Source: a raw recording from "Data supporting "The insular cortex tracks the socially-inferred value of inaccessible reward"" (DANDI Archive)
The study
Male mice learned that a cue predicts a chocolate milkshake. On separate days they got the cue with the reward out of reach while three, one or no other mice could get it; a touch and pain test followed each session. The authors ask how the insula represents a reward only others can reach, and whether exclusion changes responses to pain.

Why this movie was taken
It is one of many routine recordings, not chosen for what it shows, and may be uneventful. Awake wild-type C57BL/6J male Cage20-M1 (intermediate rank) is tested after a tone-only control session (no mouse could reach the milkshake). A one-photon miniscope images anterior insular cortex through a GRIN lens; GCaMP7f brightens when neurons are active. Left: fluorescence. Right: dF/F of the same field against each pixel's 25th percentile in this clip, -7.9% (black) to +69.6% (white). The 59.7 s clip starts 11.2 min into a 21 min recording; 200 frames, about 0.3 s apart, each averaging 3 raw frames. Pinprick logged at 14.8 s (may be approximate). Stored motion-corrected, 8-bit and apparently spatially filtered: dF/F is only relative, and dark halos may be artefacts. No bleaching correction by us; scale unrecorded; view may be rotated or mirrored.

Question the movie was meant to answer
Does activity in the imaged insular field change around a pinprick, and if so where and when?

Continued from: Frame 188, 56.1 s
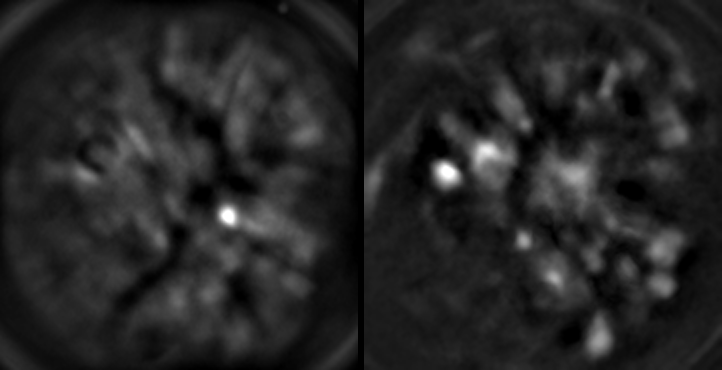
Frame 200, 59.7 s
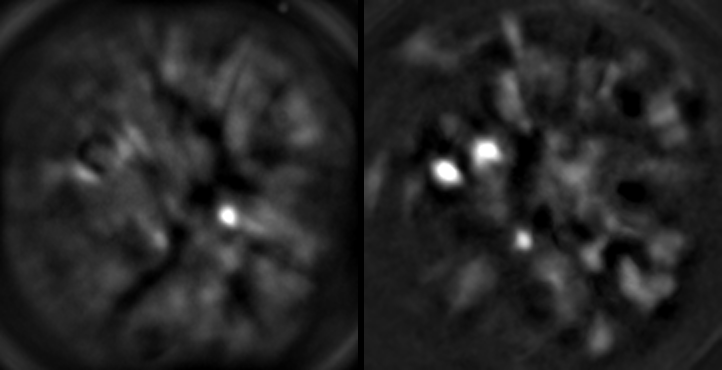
The insula ends the clip with its strongest activity in two sources on opposite sides of the dark raw ring, 41-45 s after the logged prick. The patch on the rim facing the central field, already near the top of the dF/F scale, tightens and brightens further from about 57.9 s. Raw fluorescence rises beneath it, so firing probably contributes, though the adjacent raw streak changes shape. Its neighbour outside the ring dims until about 58 s, then brightens again to the scale's limit as its raw crescent gains about a third.

The candidate cell beside the vessel brightens again over the same second or so, from about 58.5 s, with its raw spot, the clearest sign here of repeated bouts of spiking. The near-coincidence could reflect shared drive or chance. A diffuse patch beyond it and weak sources at one margin emerge, while the compact source across the vessel fades.

The central glow weakens as a dark pocket opens along the vessel, so altered vessel calibre or focus remains plausible.

Across the clip, activity turns over locally before and after the prick. One source started within a second of the log and a broader recruitment followed near 21 s, but neither is clearly caused by the prick, and one trial cannot exclude a weak or selective response.

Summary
Anterior insular neurons combine bodily and motivational signals. When they spike, calcium enters and brightens GCaMP7f, although one-photon light also pools neuropil and out-of-focus cells. In this awake mouse the field was already active at 0 s, with a central patch and a compact source leading. Activity then passed between local sites. Only a few sources rose at 13-14.7 s, fewer than near 9 s, before the logged prick at 14.8 s. A compact source started at 15.6 s, peaked near 18 s and faded. A patch across the vessel then led, peaking near 21.5 s, as about a dozen of some 70 sources rose within 1.5 s, the broadest recruitment of the clip. That patch and a central source rose together at 32.4-33.6 s, and a candidate cell beside the vessel led at about 36 s. From about 40 s the strongest signal settled beside the dark raw ring, ending as two very bright sources on opposite sides of it. The field did not shift as a whole and the ring stayed in place, so these large rises are probably firing, although focus changes and filtering halos mix with smaller signals.

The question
The movie answers this only partly. Activity in the imaged field changes around the prick, but nothing clearly marks the prick as the cause. Filtering holds the mean brightness nearly constant, so a diffuse, field-wide response cannot be tested; only separate sources can. Across the prick itself the pattern of active sources changes unusually little. The best-timed candidate is the compact source across the central patch from the vessel, starting 0.5-0.8 s after the log, but it overlies a wavy raw edge, and several sources start rising in any few seconds. The strongest change is the recruitment ending near 21 s, led by the patch beside the brightest raw cell. It is late for a direct volley, could reflect arousal or movement, and bursts of similar relative size occur away from logged stimuli in other recordings. The rises at 33.6 s and beside the ring came later still. One trial and an approximate log cannot exclude a weak or selective response.

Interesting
1. A small, round source beside the vessel brightens in seven steps, near 18, 23.5, 27.5, 41, 44.5, 52 and 59 s, with a matching raw spot and slow decay after each. It is probably one neuron firing in repeated bouts, perhaps tied to behaviour. I am fairly sure of the steps and moderately sure it is one cell. Extract its trace and align it with video across the session.

2. The brightest raw cell changes little in dF/F, between about -5 and +10%. It may express much sensor, hold calcium high or be unhealthy, and saturation in the stored 8-bit recording could hide its activity. I am sure of the steadiness, not of its cause. Check the unclipped data, then histology for nuclear filling.

3. The dark vessel gap shrinks to about half its area between 21 and 25.5 s, recovers by 37.5 s and shrinks again by 55.5 s. Vessel calibre could be changing with arousal or local activity, but refocusing or neuropil light is at least as likely, so my confidence in the cause is low. Image a plasma dye and a calcium-insensitive fluorophore alongside GCaMP, with pupil and motion recordings.

